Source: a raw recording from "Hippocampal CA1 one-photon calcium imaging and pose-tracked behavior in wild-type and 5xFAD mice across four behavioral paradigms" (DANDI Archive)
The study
A collection of head-mounted miniscope recordings from dorsal hippocampal CA1 of freely moving wild-type and 5xFAD (Alzheimer's model) mice in open-field and contextual fear tasks, some after saline or the NMDA-receptor blocker MK-801. It was made for asking how CA1 cells represent place, movement, objects and context across days, genotypes and treatments.

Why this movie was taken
It is one recording of many, not chosen for its content. Wild-type female F28, 11 months old, is in a round 98 cm arena on day 2 of 3; the clip starts 658 s into the session, about 14 min after a control saline injection. Neurons express GCaMP6s (brighter when calcium rises), imaged through a GRIN lens. Left: fluorescence, fixed contrast. Right: local dF/F above each pixel's 30th percentile, diffuse background removed, black 0 to white +68.7%; field-wide changes show only on the left. 178 frames over 59.43 s, about 0.34 s apart, each averaging 10 camera frames, so fast changes are blurred; 2.42 µm per pixel. One-photon, so out-of-focus light is included. Motion-corrected by the authors; lossy compression leaves blocky texture. The animal is not shown: by the authors' scoring it is mostly by the wall, in the middle zone at 4.2-4.7, 7.0-10.0 and 19.7-21.7 s, slower on average after about 28 s, with rearing auto-scored in six bouts, the longest 32.7-48.9 s.

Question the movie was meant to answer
Which CA1 cells change in calcium, when and where in the field, and does this relate to the animal's position, speed or rearing?

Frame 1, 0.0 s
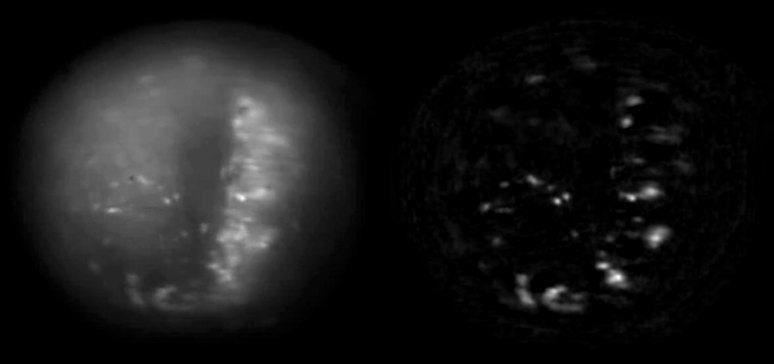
Dorsal CA1 is being filmed in an awake, exploring mouse. Its pyramidal cells receive input from CA3 and entorhinal cortex, and local interneurons restrain them, so at any moment only a minority normally fire, often in bursts. Spikes open voltage-gated calcium channels, and GCaMP6s reports the calcium that enters. Because the sensor decays over a second or more, brightness reflects recent as well as present firing. In other work, many CA1 cells fire in particular places, and speed and behavioural state also change their activity. Here the test is whether such changes track the wall, the middle zone, slowing or rearing in a saline-treated wild-type animal.

As the clip opens, with the mouse scored outside the middle zone, activity is sparse and scattered. A dense strip of labelled tissue has high fluorescence, yet only a few sites within it stand above their own baseline. Soma-sized spots are also raised across the dark gap, along with curved patches beyond the gap's lower end. The gap is probably a blood vessel or poorly labelled tissue. The largest patches exceed one cell body, so they probably combine neighbouring cells, neuropil and out-of-focus light. One frame cannot show which are rising or decaying, or link any to behaviour.

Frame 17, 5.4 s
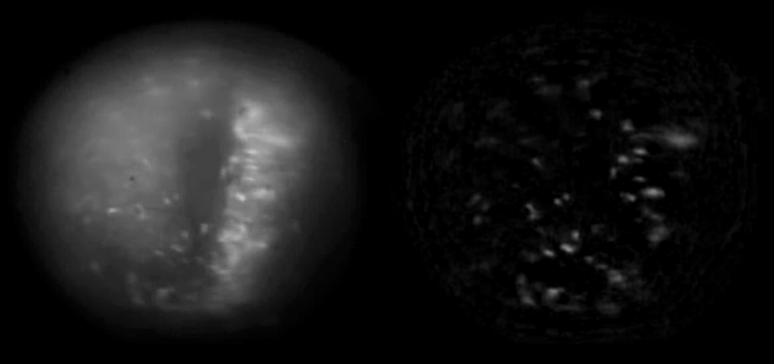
Activity is passing from one small set of CA1 cells to another. Most of the opening sites fade over several seconds: the large patches in the strip's lower half and the curved ones beyond the gap's lower end dim steadily in place, as expected when firing slows or stops, calcium is cleared and GCaMP6s unbinds it. Their fade is slow enough that some sparse firing may continue. A mid-strip site instead rises further by about 1 s before declining, so the cells do not share one time course.

Other cells join at different moments. One beside the lower end of the gap brightens by 1.7 s, with a faint thin line leading from it, possibly a dendrite, then fades. Between 4.4 and 5.4 s a small cluster nearby and a broad streak in the upper strip switch on; the streak probably includes neuropil or out-of-focus cells. The first of the cluster begins within a brief scored middle-zone visit at 4.2-4.7 s, and the others just after it. A bout auto-scored as rearing (2.6-5.2 s) overlaps most of these onsets, so one coincidence cannot establish place tuning.

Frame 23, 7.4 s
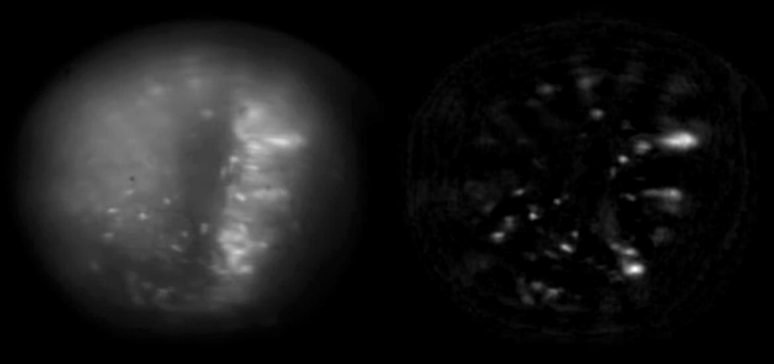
CA1 cells are now recruited one after another, some apparently firing repeatedly. The upper-strip site that had just switched on keeps climbing until about 7 s and stays high. A compact site low in the strip starts near 5.7 s and climbs for over a second. GCaMP6s responds faster than this to a brief burst, so calcium is probably accumulating over successive spikes.

In mid-strip, the earlier spot fades as a longer streak beside it brightens from about 6.4 s, suggesting a different neighbouring cell or process rather than spread from the first. The small cluster by the gap's lower end dims by 7.4 s.

The two strongest rises begin before the scored middle-zone entry at 7.0 s, so entry cannot have triggered them. The low-strip rise does start with a bout auto-scored as rearing from 5.6 s, but the streak began before it, so the two share no single behavioural trigger. Around entry, a second low-strip site, a faint band along the gap's edge (possibly processes or out-of-focus neuropil) and several cells across the gap switch on, so only these coincide with it.

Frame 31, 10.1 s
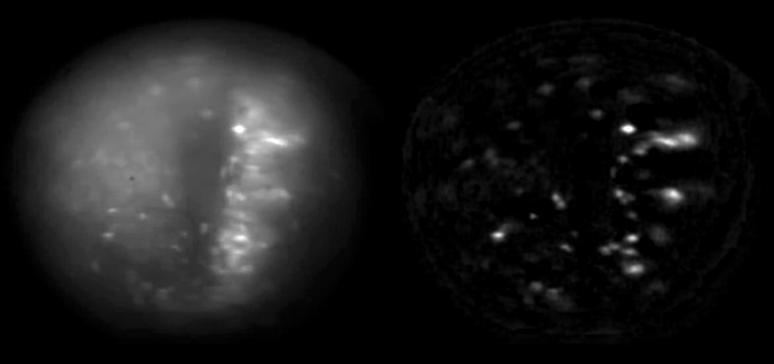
While the mouse is scored in the middle zone, new CA1 cells join and several already active ones stay up. A soma-sized cell at the upper strip's gap edge, barely above baseline at 7.7 s, is clear by 8.4 s, climbs until about 9 s and is still bright at 10.1 s. Its centre reaches the recording's brightness ceiling, but its dimmer rim also holds for a second, which suggests continued spiking. A low-strip cell follows almost the same onset, perhaps through shared input, although neither need drive the other.

The mid-strip streak condenses into a bright, rounded end with a fainter tail, probably a soma and process, though overlapping cells could look similar. The band along the gap fades by about 9 s, while the lowest strip site dims slowly.

Between 9.1 and 10.1 s, spots appear at the mid-strip edge, then an elongated pair across the gap, near the scored exit at 10.0 s. The two earlier onsets fall inside this visit but also inside a bout auto-scored as rearing until 9.1 s, so a single crossing cannot separate place, posture and movement.

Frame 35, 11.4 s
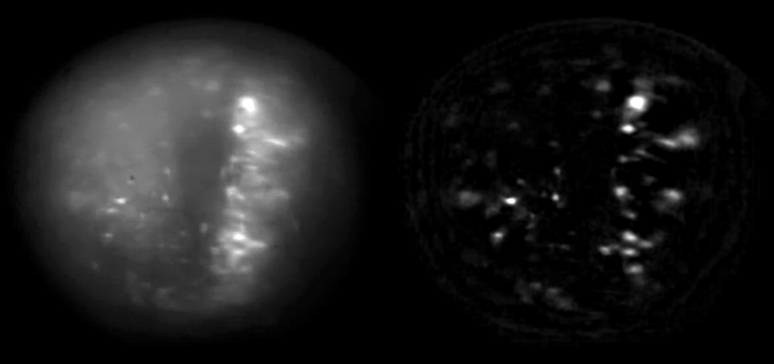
With the mouse scored back outside the middle zone, CA1 recruits fresh cells while earlier ones quieten only gradually. The strongest newcomer lies at the top of the strip: it emerges by 10.4 s and is still climbing at 11.4 s, so it is probably adding spikes throughout. It is broader than the gap-edge cell beside it and has a diffuse skirt, suggesting neighbouring cells or out-of-focus light contribute.

Across the gap, a compact cell goes from near baseline at 10.7 s to bright by 11.1-11.4 s, perhaps a brief burst. The elongated pair now separates: one member brightens at 10.4 s as its partner fades, so they are probably two cells or processes with different activity.

The gap-edge cell that switched on inside the zone stays bright, while the upper and mid-strip streaks decline slowly. Its persistence 1.4 s after exit argues against a sharp zone boundary, although slow sensor decay could contribute. The new onsets follow exit, but position and movement remain inseparable.

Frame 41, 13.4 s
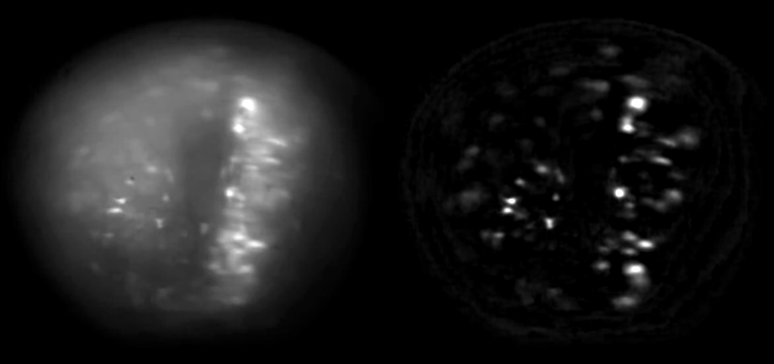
CA1 activity keeps turning over with the mouse outside the middle zone, so new recruitment does not need a zone crossing. Across the gap, a small Y-shaped source goes from near baseline at 11.4 s to bright by 12.1 s, then only slowly dims: probably a brief burst followed by slow sensor decay. Its shape could be a soma with proximal dendrites, or touching cells. By 13.1-13.4 s a cell switches on right beside the compact one that fired earlier, while weaker neighbours toward the gap also rise.

In mid-strip, a diffuse gap-edge spot fades until about 12.4 s, then a tighter, brighter one appears at nearly the same place by 13.1 s. This is either renewed firing or a sharper-focused neighbour overlapping the first. Low in the strip, one cell climbs as its neighbour dims, and another further down builds over more than a second, suggesting repeated spikes.

The top-strip site stays high more than 3 s after exit. The gap-edge signal does too, but part of that is new: a source about 15 µm above the cell switches on by 12.4 s, where a spot was raised at the clip's start. Neighbours can therefore prolong an apparent single-cell response, which weakens it as evidence against a zone boundary.

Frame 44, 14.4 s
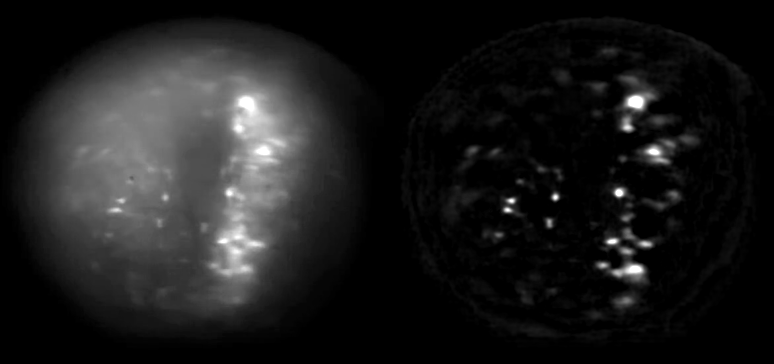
CA1 brightens as a whole while separate cells keep joining at their own moments. Fluorescence climbs about 12% from 12.1 s to its highest so far at 14.1 s, in the strip, the gap and the far side together, as the mouse averages 12 cm/s, then begins to fall. Summed activity in out-of-focus cells and neuropil could produce this, though blood flow or slight brain movement could contribute. No scored zone crossing accompanies it.

In the upper-middle strip, a source between two streaks emerges by 13.8 s and climbs through 14.4 s as the streak just below it fades, so they are probably different cells or processes. A low-strip cell by the gap appears at 13.8 s, is bright by 14.1 s and then levels off.

Across the gap, a round cell stays faint until 14.1 s, then brightens sharply by 14.4 s, the fastest onset here and consistent with a short burst. Meanwhile the Y-shaped source and weaker neighbours keep dimming, which fits calcium clearance and slow sensor decay.

The compact mid-strip gap-edge spot holds its level for a second, suggesting continued spiking. The top site also stays high, while its gap-edge neighbour declines a little, so their shared activity is parting.

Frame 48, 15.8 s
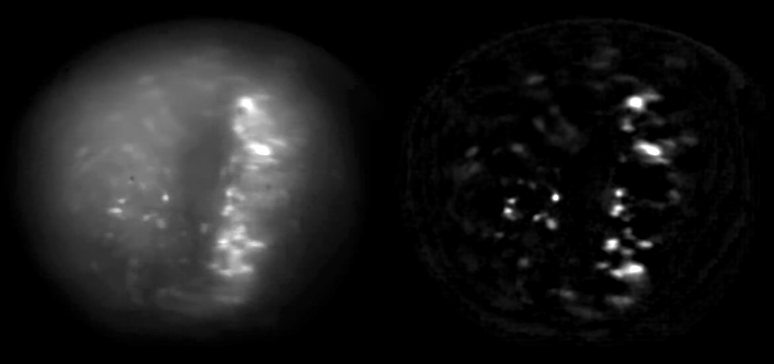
CA1 recruits a small group almost together. By 15.4 s, a mid-strip cell just below the compact gap-edge spot, a low-strip gap-edge site and two spots around the fading Y-shaped source have all begun to rise, and most are brighter by 15.8 s. Shared input could align these onsets, but so could chance. No scored middle-zone crossing accompanies them, and they start about a second into a bout auto-scored as rearing (14.3-15.9 s).

The round cell across the gap peaks at about 15 s and loses only about a tenth by 15.8 s. It is therefore probably still spiking, rather than fading after the single short burst I suggested earlier. A thin curved line, possibly a dendrite, leads from it from 14.8 s.

The upper-middle strip source grows into an elongated patch, while the top site begins to dim and its gap-edge neighbour fades further, as expected when firing slows. Beyond the gap's upper part, a broad, soft haze builds gradually, probably from out-of-focus cells or neuropil. The tissue-wide glow also drops back from its peak by 14.8 s.

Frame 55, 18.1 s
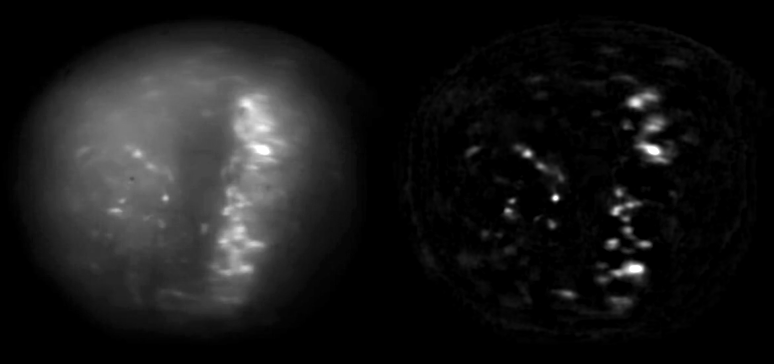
CA1 switches on a new chain of sources across the gap, well before the next scored middle-zone visit. Its spots are near baseline at 16.5 s except for a faint upper end, appear along most of its length by 16.8 s, then sharpen and hold through 18.1 s. Near-simultaneous onset fits calcium entering along one neuron's process, or several cells driven together; its spots and thin links cannot settle which. The chain points toward the round cell, which was already active and shows no matching rise, so belonging to that cell is unproven.

In the upper strip, a source between the top site and the elongated patch climbs from 16.5 s, probably adding spikes, while the top site dims. A thin streak also lights beside the mid-strip cell by 16.8 s, possibly a process.

Much of the earlier near-synchronous group is fading, including the mid-strip cell after about 16.1 s. The broad haze disappears by about 17 s, so that out-of-focus activity was brief.

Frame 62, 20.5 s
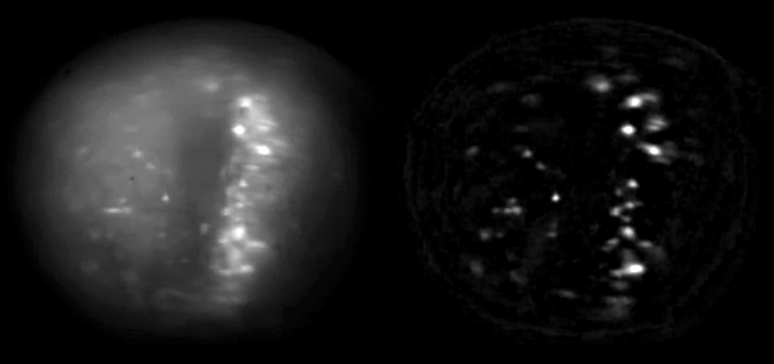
CA1 shifts activity back into the upper strip as the mouse nears its next scored middle-zone visit at 19.7 s. A gap-edge cell stays weak through 18.8 s and is bright by 19.5 s, at the same position as the cell that switched on during the 7.0-10.0 s visit. Such a repeat is what a place-related cell would produce, but this rise begins just before entry as the mouse speeds up, so approach, speed or chance remain possible. By 20.5 s the signal is spreading a few micrometres along the gap edge, so an adjacent cell is probably joining it.

The top site re-brightens over the same interval, and a broad source above the gap, probably out of focus, appears with them, perhaps through shared input. After entry, a mid-strip cell emerges by 19.8 s and climbs to 20.5 s, while a lower neighbour also strengthens.

Across the gap, the chain fades along its length as calcium clears, yet the round cell stays bright. Their different decay further weakens the idea that they belong to one neuron, though a soma and its dendrites can clear calcium differently.

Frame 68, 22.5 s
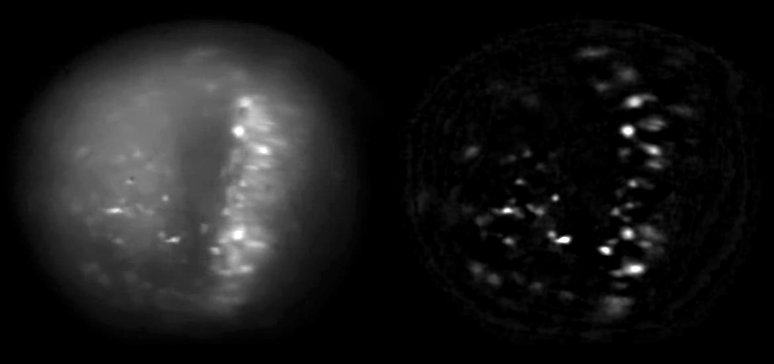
CA1 adds cells both during this middle-zone visit and just after its scored exit at 21.7 s. Two begin rising together by 20.8 s and then part. The low-strip cell at the gap's edge climbs to a peak at about 21.5 s and then begins to fade, whereas a small cell across the gap peaks by 21.2 s and fades at once, as after a brief burst. Shared input could start both without sustaining both.

By 21.5 s a forked source appears beside the round cell as that cell dims. This could be a neighbouring cell or process, and their opposite changes argue against simple spread of activity. After exit, an elongated source emerges beside the fading small cell by 22.2 s and brightens further, while another in the far cluster jumps at 22.5 s.

The upper gap-edge signal stays near its peak 0.8 s past exit, but its centre has moved about 5 µm from where it was at entry, against the slight drift of the tissue. A neighbour that joined during the visit therefore probably carries much of it, and the first cell's own response may end sooner. Its persistence is weak evidence for a field beyond the zone.

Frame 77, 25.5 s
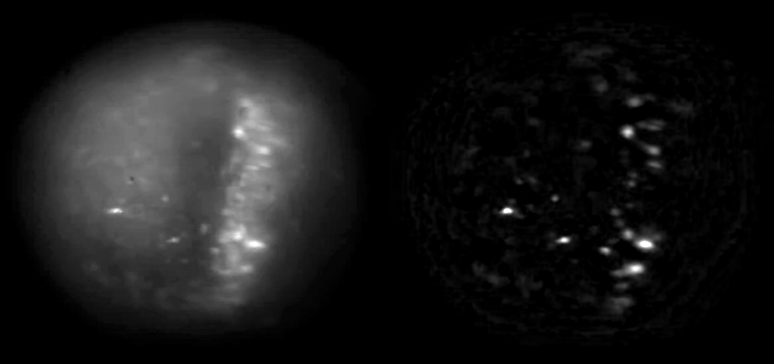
CA1 activity now contracts to fewer sources, as most cells recruited around the last middle-zone visit go quiet; roughly half as many sites stand clearly above baseline as 3 s earlier. Across the gap, the forked source and many weak cells fade steadily, as do several in the mid-strip, fitting calcium clearance with little replacement firing. The mouse is scored outside the middle zone and averages 13 cm/s from 24 s, as fast as anywhere in the clip, so neither zone nor slowing explains the decline. It starts during a bout auto-scored as rearing (22.3-24.1 s).

One low-strip cell does the opposite: faint at 22.8 s, it is very bright by 23.5 s, peaks near 23.8 s and is still bright, though shrinking, at 25.5 s, while its gap-edge neighbour dims. The far-cluster source also stays bright as its flanking extensions fade, perhaps a soma outlasting its processes or a separate neighbour.

A soft source appears inside the dark gap by 24.5 s and soon weakens, so the gap is not wholly silent; active cells or neuropil may lie there out of focus. The upper gap-edge signal dims only gradually, still visible 3.8 s after exit, now centred on the neighbour that joined last.

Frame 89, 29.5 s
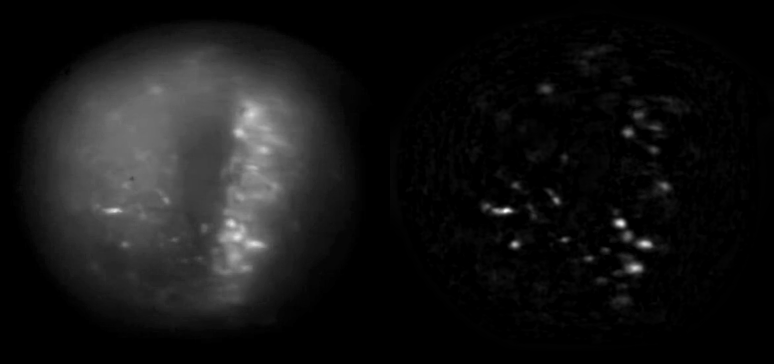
CA1 recruits cells again after its brief contraction, with no scored middle-zone crossing. Two sources on opposite sides of the gap go from faint to bright by 26.2 s and then fade at different rates: the low-strip gap-edge cell stays near its peak from 26.5 to about 28 s and has lost about a third by 29.5 s, while the small one across the gap starts down at once and halves, as after a short burst. The first probably fired for longer. A second segment appears beside the fading one by 27.5 s, leaving a bent pair that could be a soma and process or two neighbours.

Near the gap's lower end, another source appears by 27.5 s with a thin line leading from it at 28.2 s, possibly a dendrite, then fades. The far-cluster source extends outward again by 28.2 s, while a compact cell below it and one at the mid-strip's outer side brighten through 28.9 s.

These last onsets roughly coincide with the start of the slower period, so slowing does not simply silence CA1. Yet from 28.9 to 29.5 s the tissue-wide glow drops about 5%, the first hint of a broader quietening. One transition cannot show speed tuning. The upper gap-edge signal keeps dimming.

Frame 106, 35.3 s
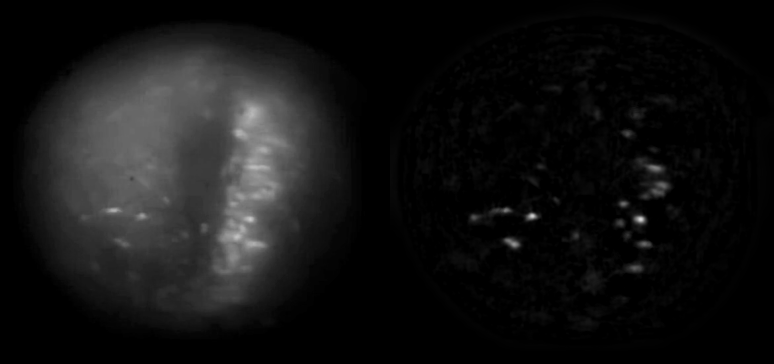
CA1 as a whole quietens as the mouse slows to 1-2 cm/s, before the long rearing bout is scored at 32.7 s. The tissue-wide glow falls a further 5% by about 33 s and then levels off, and fewer sites stand above baseline. Less excitatory drive in the still animal could do this, as could the ending of earlier bursts.

Some cells still join. A low-strip cell is absent at 33.2 s, begins at 33.6 s, is very bright by 34.2 s and still bright at 35.3 s. A source across the gap, only weak beforehand, jumps over the same second. Shared input near rearing onset could drive both, but one bout cannot show rearing tuning. By 35.3 s a streak in the upper mid-strip has joined them.

Other recruitment precedes the bout. The patch at the mid-strip's outer side has broadened by 30.6 s, and a gap-edge cell and an outer far-cluster source have appeared by 31.6 s. Below the far cluster, a cell dims, then a wider source rises beside it, fades and returns as two lobes by 34.2 s, so neighbouring cells probably overlap there.

The established low-strip cells and the upper gap-edge signal fade slowly throughout, so their decline began before rearing and probably reflects calcium clearance with waning firing.

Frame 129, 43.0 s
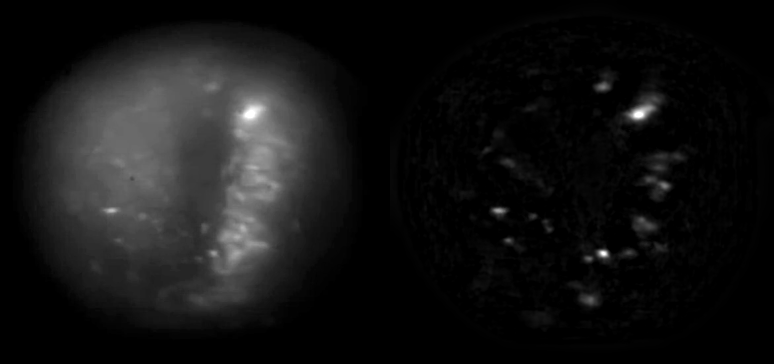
CA1 keeps replacing its active cells throughout the rearing bout, so no steady "rearing" group emerges, and overall activity stays low. The low-strip cell and its partner across the gap, which brightened near rearing onset, fade over several seconds, with the partner much weaker by 37.9 s. Their response was therefore probably transient, even if rearing drove it. A mid-strip gap-edge cell and a low-strip one take over by 37.9 s and fade by 40.3 s, as the far-cluster source and small neighbours across the gap rise together, perhaps through shared input.

The strongest activation comes late: a source near the top of the strip is modest at 42.3 s and intensely bright by 42.6-43.0 s, about 10 s into the bout, suggesting vigorous burst firing. It lies about 30 µm below the earlier top site, between it and the upper gap-edge cell, and neither of those brightens. It is therefore probably a different cell, firing well outside the middle zone, and even close neighbours keep their own timing.

At the gap's lower end, one cell with a faint line, possibly a dendrite, is bright at 40.3 s; a separate neighbour dominates by 43.0 s. Sources above the gap and below the strip persist for seconds, their blur suggesting out-of-focus cells.

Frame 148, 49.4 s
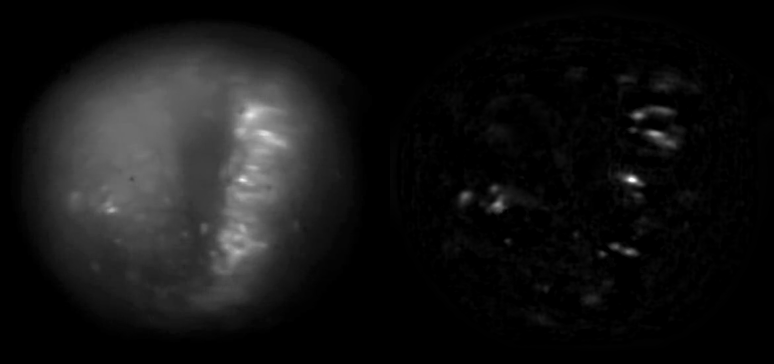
CA1 hands activity to a new set of cells late in the rearing bout, then two sites surge around its scored end at 48.9 s. A gap-edge cell in mid-strip, near baseline until 48.7 s, is intensely bright by 49.4 s; a weaker source active since 46.3 s lies about 18 µm deeper in the strip and is probably a neighbour. Part of the far cluster jumps over the same second, and the tissue-wide glow begins to lift. Shared input at the end of rearing could drive all of these, though the sampling cannot show whether they preceded it.

Other recruitment began well within the bout. By 46.3 s a low-strip pair and a streak in the upper strip have appeared; the pair then dims, while the streak brightens and lengthens outward by 49.4 s, suggesting continued spiking and perhaps a neighbour or process joining. An outer far-cluster source instead builds over about 3 s.

The source that fired so strongly at 43.0 s dims slowly and rises again slightly near 47 s, so it probably fired again, while several mid-strip cells and the lower-gap cell fade. Turnover thus continues throughout rearing, with no sign of a stable rearing group.

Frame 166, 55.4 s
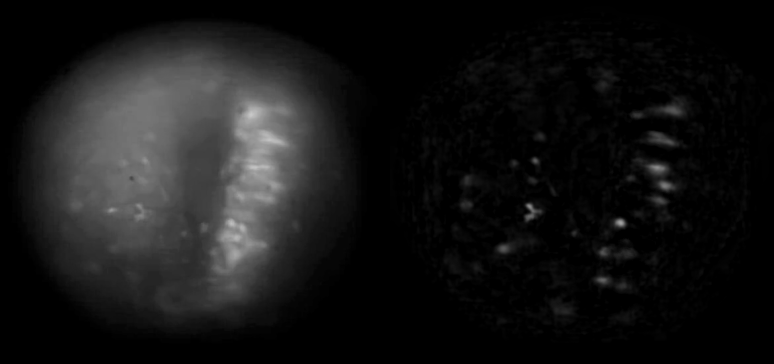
CA1 brightens as a whole as the long rearing bout ends and the mouse moves again. The tissue-wide glow rises about 11% from 49.0 s to 51.0 s, with mean speed 7 cm/s at 50-52 s, and sinks back by 53.7 s after it slows. Movement-related drive could raise many unresolved cells together, though blood flow or brain motion could contribute.

Individual cells still join one after another, with no scored middle-zone crossing. A compact, soma-like cell low in the strip is near baseline at 49.4 s, very bright by 50.4 s and fading from about 51.7 s. It occupies the same spot as the gap-edge cell that fired at 26.2 s, so the same cell probably fired twice by the wall. The mid-strip gap-edge cell and the far cluster that surged around the end of rearing fade over several seconds, so their response was transient.

Across the gap, a small cell peaks near 52.4 s and dims; by 54.4 s a branched source spreads over the same place, its brighter lobe some 20 µm away. An overlapping neighbour may have joined, or the cell fired strongly enough to reveal its dendrites. Small cells nearby and a thin process light up at staggered times.

By 55.4 s three adjacent outer mid-strip sources have risen together, perhaps through shared input, as the streaks in the upper strip slowly dim.

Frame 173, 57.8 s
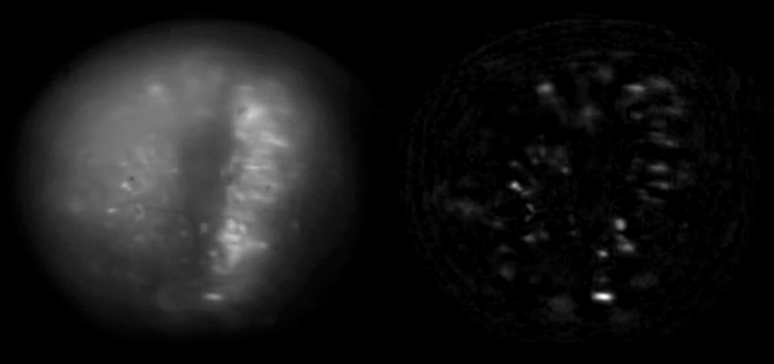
CA1 recruits several separated cells in quick succession while the mouse remains outside the middle zone. A compact cell at the far edge of the gap goes from near baseline at 55.7 s to bright by 56.1 s, then dims from 56.4 s, as after a brief burst. A second wave follows between 56.4 and 57.1 s. An elongated source at the foot of the strip appears and climbs steeply to 57.8 s, probably through continued spiking. A cell beside the branched source lights up with a short tail, possibly a dendrite, and low-strip neighbours rise too. Shared input could align these onsets, but their later courses differ: the gap-edge low-strip spot already fades as the foot source grows.

The branched source loses its brighter lobe first, leaving a thin Y, which fits either a dimming soma or an overlapping neighbour. The three outer mid-strip sources decline together, still consistent with shared drive. Soft patches above the gap emerge by 57.4-57.8 s, probably out-of-focus cells or neuropil, as the tissue-wide glow rises about 5%. No rearing is scored here, so this wave does not need it.

